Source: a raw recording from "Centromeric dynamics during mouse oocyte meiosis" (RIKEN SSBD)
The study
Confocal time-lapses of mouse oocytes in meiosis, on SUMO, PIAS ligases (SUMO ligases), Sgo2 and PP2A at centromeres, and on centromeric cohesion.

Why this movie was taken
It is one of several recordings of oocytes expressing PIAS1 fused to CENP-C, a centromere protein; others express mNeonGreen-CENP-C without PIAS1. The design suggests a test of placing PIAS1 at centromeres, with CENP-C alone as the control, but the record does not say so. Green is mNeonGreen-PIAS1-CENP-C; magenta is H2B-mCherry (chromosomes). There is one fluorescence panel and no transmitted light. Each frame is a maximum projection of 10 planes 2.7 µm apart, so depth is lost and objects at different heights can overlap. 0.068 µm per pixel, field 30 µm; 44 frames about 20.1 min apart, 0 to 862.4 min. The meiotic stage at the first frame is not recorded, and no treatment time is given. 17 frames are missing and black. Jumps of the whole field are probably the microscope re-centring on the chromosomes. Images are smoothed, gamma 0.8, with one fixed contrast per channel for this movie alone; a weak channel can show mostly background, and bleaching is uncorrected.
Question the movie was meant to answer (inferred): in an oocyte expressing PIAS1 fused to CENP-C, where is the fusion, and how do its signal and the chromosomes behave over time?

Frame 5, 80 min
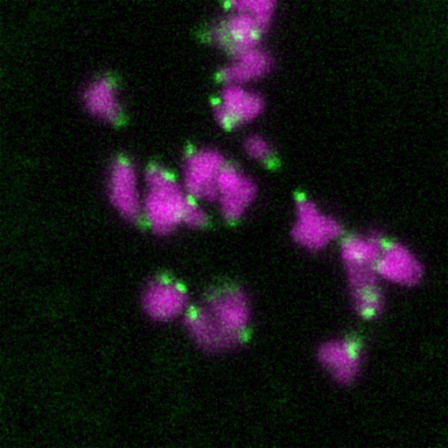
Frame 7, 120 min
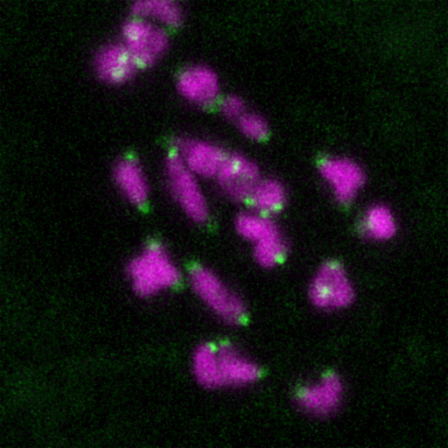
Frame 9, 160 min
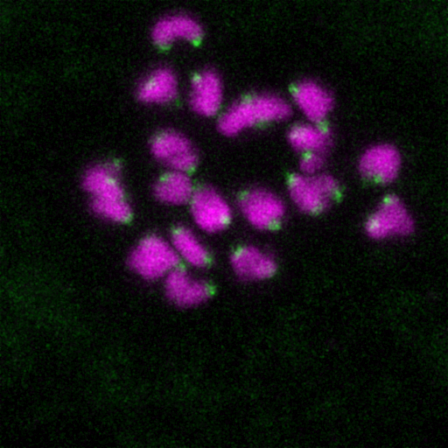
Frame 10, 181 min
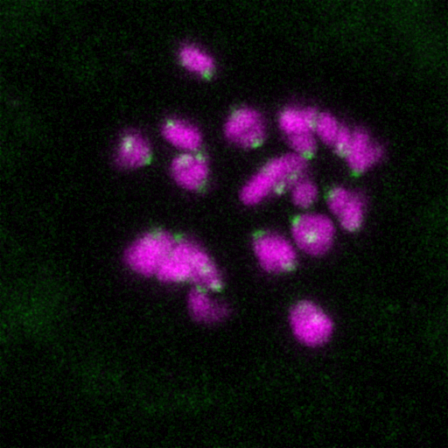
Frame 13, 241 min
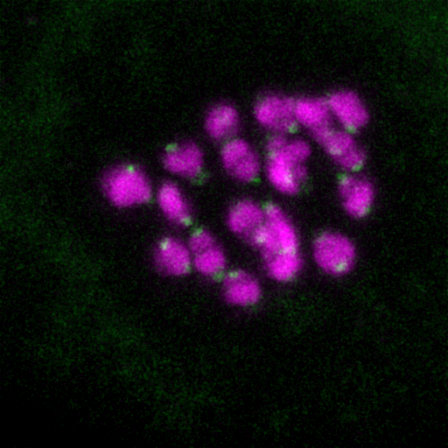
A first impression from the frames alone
Oocytes with the fusion divide once while CENP-C-only oocytes do not: loss of the fusion may be linked to permission for anaphase I. Seen here: the foci dim strongly from 80 to 401 min, and homologues are in two sets by 481 min. From the notes on sister recordings: three of three oocytes with PIAS1-CENP-C divided once, whereas three of three with CENP-C alone kept bright foci and showed no anaphase by 742-873 min. Inference: the two differences may be one. Excess CENP-C that stays at kinetochores might hold the spindle checkpoint on or block the chromosomes from separating, while a fusion that leaves (perhaps through local SUMOylation) relieves that block. PIAS1 at centromeres could instead silence the checkpoint or help separase directly. The groups are small, and expression level, filming day, starting stage and light dose are not matched, so this is a hypothesis only.

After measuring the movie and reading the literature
A CENP-C-only egg divides, breaking the proposed rule
In 2 of 2 eggs checked, PIAS1 joined to CENP-C faded from the centromeres and the egg divided, but 1 of 4 eggs carrying CENP-C alone also divided with its spots still bright, so bright CENP-C spots do not always prevent the first division.

The group contrast fails: 1 of 4 CENP-C-only oocytes divided. Cause could not be tested, as there is no ligase-dead, uninjected, expression-matched or checkpoint-stained group.

The proposal was that PIAS1-CENP-C leaves centromeres and so permits anaphase I, while CENP-C alone stays and blocks it. The fading is seen. In the main oocyte focus contrast falls from 0.50 at 80 min to 0.14 at 401 min and close to noise by 521 min, with flat far background. It has one plate at 401 min and two sets at 481 min. A second PIAS1-CENP-C oocyte, L7, also fades and divides, at 421 min. That is 2 of 2 opened; L21 and L27 were not opened. CENP-C-only foci keep 75-90% of early contrast late in filming or just before division, in 4 of 4, so bleaching alone is unlikely, though laser settings are unknown.

Three CENP-C-only oocytes stay in one plate to the end: L20, L1, L4. L16 has a bright-foci plate at 467 min, a protruding polar body in transmitted light at 497 min and two chromosome sets later. Its foci were about 90% of early contrast before division. The first reader's 'three of three' left it out. Projection or averaging could not create a polar body or two separated sets.

Before or around anaphase, the main oocyte, L7 and L16 therefore hold about a third, two thirds and nine tenths of early contrast. No common low level precedes division (inference, three oocytes).

Some measurements favour the proposal. L7's foci begin to fade at about 330 min, a quarter is gone by 391 min and nearly half by the anaphase frame. L16's foci drop around and after anaphase, then partly return, so a quick fall at onset is not excluded. Three of four CENP-C-only oocytes fail. Yet Fisher's p is 0.40 for opened movies and 0.14 with the unopened notes added. L16 and L20 share construct and filming date but differ in outcome. Dose-dependent harm from extra CENP-C remains possible, and a retained fusion was never observed, so whether it would block is unknown.

The nearest paper that I opened, PMC6981222, shows that CENP-C becomes hyper-SUMOylated and leaves centromeres when SENP6 is lost in human cells. The likely source, Ding et al. 2018, could not be read; it is described as concerning cohesion after anaphase I. What may be new is only the fading in 2 of 2 oocytes, and the source may report it. The link to anaphase should be dropped in its present form.

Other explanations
Dose-dependent excess of CENP-C delays or blocks anaphase I, with L16 a low-expressing escape: for, 3 of 4 do not divide for at least about 660-800 min after breakdown (L1, L4, L20); against, untestable here since contrast is set per movie and there is no uninjected control; about 35%.
PIAS1 at centromeres actively promotes anaphase: for, 2 of 2 opened divide (4 of 4 with unopened notes); against, L16 divides without it; Fisher p = 0.40 for opened movies (2/2 vs 1/4), 0.14 with notes (4/4 vs 1/4), and 0.10 even for the first reader's 3/3 vs 0/3; about 12%.
Chance, oocyte quality, filming day or light dose: for, L16 and L20 share construct and filming date but differ in outcome, and L20 broke down later with chromosomes clumped early; against, failures span both days; about 45%.
(These three may act together; the figures are weights for the group difference, not for the fading.)
Bleaching or focus as sole cause of the fading: against, CENP-C-only foci last and L26 background is flat; not excluded, since laser settings and raw intensities are not given; about 10%.
Missed anaphase in black frames: against, last frames of L1 and L4 show one plate, with pairing clear in L1; under 5% for L1, about 10% for L4.

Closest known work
Nearest opened: PMC6981222 (passages read). In human cells losing the SUMO protease SENP6, CENP-C and CENP-I become hyper-SUMOylated and CENP-C leaves centromeres without loss of total protein. Same: a SUMO-linked loss of CENP-C. Differs: somatic cells, no PIAS fusion, no oocyte anaphase timing.
PMC12436617 (passages read): cites Ding 2018 for SUMO and PIAS in cohesin maintenance after anaphase I, targets unknown. Same: mouse oocyte, PIAS, pericentromere. Differs: no CENP-C fusion, no link to anaphase onset in the passages read.
PMC6726658 (abstract only): SENP6 needed for assembly of the inner-centromere network.
PMC2082075 (abstract only): changing Mad2 levels affects segregation and checkpoint control in mouse meiosis I; different protein.
PMC9656630 and PMC13336412: opened by word search only, no match.
No paper on CENP-C overexpression arresting mouse meiosis I was found. Left as possibly new: only the fading of PIAS1-CENP-C in 2 of 2 oocytes, which the unread source may already report.

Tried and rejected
First focus measurement returned no output and was replaced by one with a Gaussian background. Absolute focus values are not compared between movies, because contrast is set per movie; only within-movie ratios are used.
Processing: maximum projection, clipping and smoothing can blur or merge foci and distort the ratios, and out-of-frame sets make post-division values rough. They cannot make a polar body in transmitted light or two well-separated sets, so they do not explain L16's division. Black frames leave L26's onset bracketed at 401-481 min.
Against my reading: L16's foci also drop, from 0.42 at 451 min to 0.28 at 496 and 0.17 at 586, then return to about 0.29. The onset falls between frames 32 and 34, so a quick fall at onset is not excluded; the return and the field jumps suggest depth or overlap as part of it (inference). An earlier draft said that most of L7's loss came after anaphase; the numbers show nearly half lost by 421 min, and that is corrected here. A last search was refused, the limit being reached.

